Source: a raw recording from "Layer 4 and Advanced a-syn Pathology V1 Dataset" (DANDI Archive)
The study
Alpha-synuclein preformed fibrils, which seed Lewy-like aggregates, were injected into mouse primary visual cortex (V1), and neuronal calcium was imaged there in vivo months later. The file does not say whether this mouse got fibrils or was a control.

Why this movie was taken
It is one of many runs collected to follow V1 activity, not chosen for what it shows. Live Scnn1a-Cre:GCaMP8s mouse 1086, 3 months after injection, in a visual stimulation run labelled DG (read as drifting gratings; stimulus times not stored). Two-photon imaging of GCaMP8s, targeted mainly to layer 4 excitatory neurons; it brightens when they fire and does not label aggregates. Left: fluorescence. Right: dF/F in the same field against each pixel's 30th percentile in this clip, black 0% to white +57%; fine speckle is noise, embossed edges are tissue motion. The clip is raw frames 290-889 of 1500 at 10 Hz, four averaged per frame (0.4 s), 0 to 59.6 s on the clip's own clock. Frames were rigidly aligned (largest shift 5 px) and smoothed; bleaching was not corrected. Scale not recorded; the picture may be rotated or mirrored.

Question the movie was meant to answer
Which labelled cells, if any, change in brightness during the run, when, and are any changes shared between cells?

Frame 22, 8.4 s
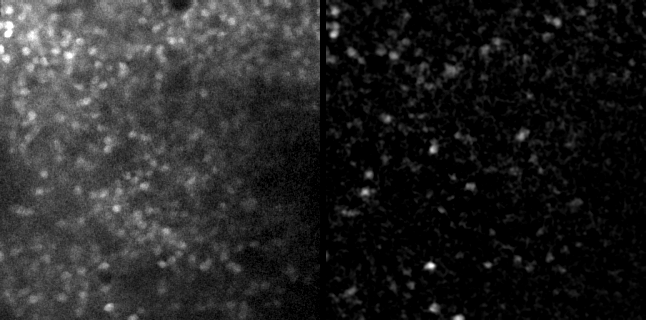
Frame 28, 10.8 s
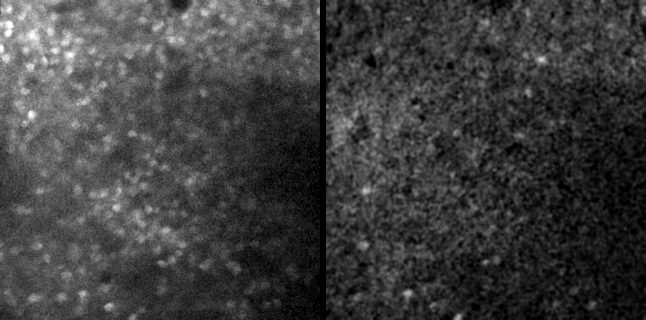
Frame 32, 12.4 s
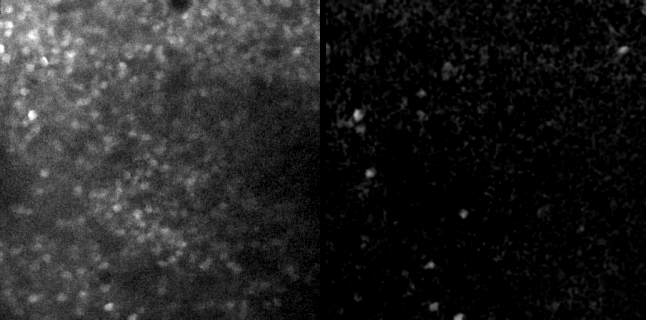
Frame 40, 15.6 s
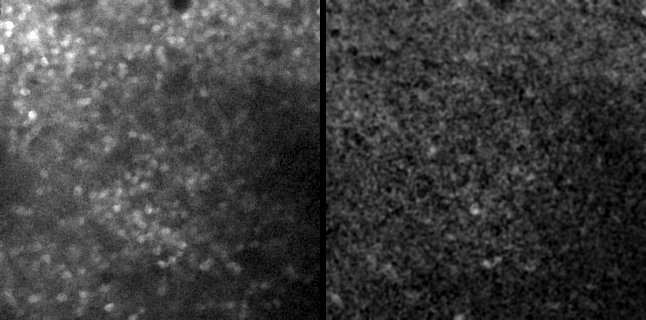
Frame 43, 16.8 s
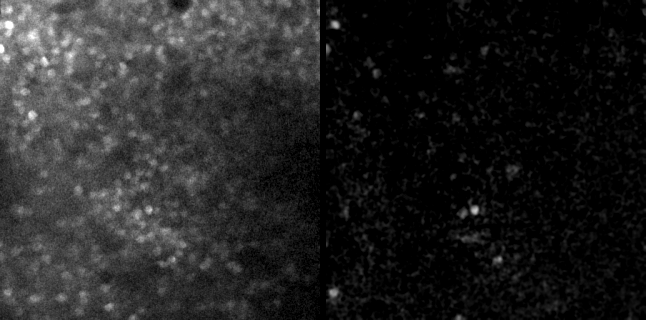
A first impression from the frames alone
One neuron seems to run opposite to the population: bright in quiet tissue, dark in large shared elevations. At contact-sheet resolution, one soma position is clearly raised when the field is low (25.2, 37.2, 50.8, 52.4, 56.0 to 56.4 s). It is a dark spot, at or below its own baseline, when diffuse signal is high (6.8 and 42.4 s, probably 43.2 to 44.0 s). Earlier notes treated these as an ordinary side neuron and, separately, as unexplained dark spots. Inference: the cell could be suppressed by the stimulus, running or arousal that raises the rest, perhaps through local inhibition. Alternatively, its broad outline could mean it lies at the edge of the focal plane, entering focus in troughs and leaving in rises. In that case it would reveal axial motion behind the shared swings. The match is by eye across selected frames.

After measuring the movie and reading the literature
A neuron on its own schedule, not inverse
One visual-cortex cell that seemed to switch off whenever its neighbours lit up shows no detectable inverse link to the shared brightness swings in either of the two one-minute clips in which it could be found; the impression came from which frames were compared.

The tests that would show why this cell dims, alignment to gratings, running and pupil, and a z-stack, cannot be run: the record holds none of these. What can be tested is whether it runs opposite to its neighbours.

In layer 4 of visual cortex, a neuron that goes quiet whenever others become active would point to inhibition or a suppressive stimulus. The first reader proposed one such cell from chosen frames. The cell is real: one compact soma produces the bright spots at 25, 37, 51, 52 and 56 s and the dark spots at 6.8 and 42 to 44 s. Matching them to one neuron was correct.

The inverse relation is absent in 2 of 2 clips in which this neuron was found. Its raw brightness follows the field weakly (r=+0.35). After subtracting the surrounding ring there is no relation (r=-0.02; near zero or positive with five ring sizes and two usual weights), and the most negative lag is no lower than chance gives (p=0.30). Its local signal is equal in bright and dim field states (127 and 131 counts). At 58.0 s cell and field are both high; around 46 s both are low. A month later, in a spontaneous run, r=+0.13.

Frame choice explains the impression. Sliding the cell's own signal in time, so that any true link is broken, still meets the bright-when-low and dark-when-high criterion in 88% of shifts. Twenty-one of 324 somata meet it, fewer than the 43 expected from shifted data. A cell with slow, large changes will do so in a 60 s excerpt.

Some measurements lean the other way. The dips at 42.4 and 44.0 s fall in very bright field frames; its raw coupling is among the weakest of 356 somata; and the soma-to-ring ratio falls slightly when the field rises (r about -0.22). Dilution by neuropil cannot make the holes by itself: a static soma would have read +8 and +12% at 6.8 and 42.4 s, where this cell reads about zero. It was truly dim then. An inverse component under about 10 counts per field SD would be missed.

Axial motion is not supported: profile and amplitude match between field states, although small shifts cannot be excluded. That the slow changes are calcium activity is inference.

Across six movies, strongly inverse cells exceed chance consistently only with full ring subtraction, which can create negative signals (PMC5823956). Weakly coupled neurons in visual cortex are already described (PMC7224697), and so are excitatory V1 cells inhibited by running (PMC5030095). Nothing new remains.

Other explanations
(1) Suppression by stimulus, running or arousal: 5%. For: real dips at 6.8 and 42 to 44 s; weakest raw coupling percentile. Against: no correlation, counterexamples. The decisive test, alignment to stimulus, running and pupil, cannot be run.
(2) Axial motion: 4%. Against: radial profile nearly identical in high and low field states (0.49 vs 0.51 of peak at 4 px; amplitude 167 vs 170 counts); image similarity unrelated to field (r=0.03) or soma (0.08); residual lateral shift under 0.4 px. Other way: field contrast falls slightly with field mean (r=-0.22), and horizontal shift correlates weakly with the soma (r=-0.25). No z-stack, so small axial motion is not excluded.
(3) Different cells: <2%; same position within about 2 px.
(4) Dilution of a static soma by neuropil: 3%. It contributes, but a simulated static soma gives 0 bright and 0 dark frames by the reader's criterion.
(5) Bleaching: rejected; the soma does not decline overall and is high in the last 10 s.

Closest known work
Nearest: PMC7224697 (passages read): population coupling in visual cortex and weakly coupled 'soloists', citing Okun et al. 2015 (not opened). Same: a cell weakly tied to the population. Differs: network model plus Allen data, neuropil removed, many cells. Nothing is left as new.
PMC5030095 (passages read): mouse V1, locomotion; in darkness 10% of layer 2/3 excitatory cells decreased with running; layer 4 not significantly different from layer 2/3 in locomotion modulation. A truly inverse cell could be of this kind. Differs: running was recorded.
PMC5823956 (passages read): neuropil subtraction can create negative signals and transients. Same: a likely reason for apparent inverse cells at full subtraction. Differs: a method paper.
PMC8643497 (passages read): fibril-seeded mice, S1, raised whisking-linked pairwise correlation. Differs: area, injection site and readout.

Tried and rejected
Ring weights 0 to 1.5, five ring sizes, high-pass filtering, halves and thirds, lags to +/-4.8 s, circular shifts, injected inverse signals, static-soma simulation, focus and motion proxies. Other inverse candidates in the main movie: (y60,x44) r=-0.31, shift p=0.007, and (y271,x178) r=-0.43, p<1/135, both halves -0.42. They are not claimed: r<-0.3 occurs in 0.9% of 339 somata vs 1.3% in shifted controls (0.9 vs 0.3% in the 324 of), the second exceeds its ring by only 5 counts, and at weight 0.7 the lowest r is -0.11. My earlier wording that the display supplies the illusion was too strong: dilution alone does not make the holes, so the class is changed from artefact to not real.
PROCESSING: averaging four raw frames (0.4 s) hides faster inverse events but cannot make 5 to 10 s epochs. Excerpting 60 s leaves few independent slow epochs (shift null SD 0.19), which favours chance matches. Clipping at 0% and the 30th-percentile baseline shape the look; about 1% of left-panel pixels are clipped to black.

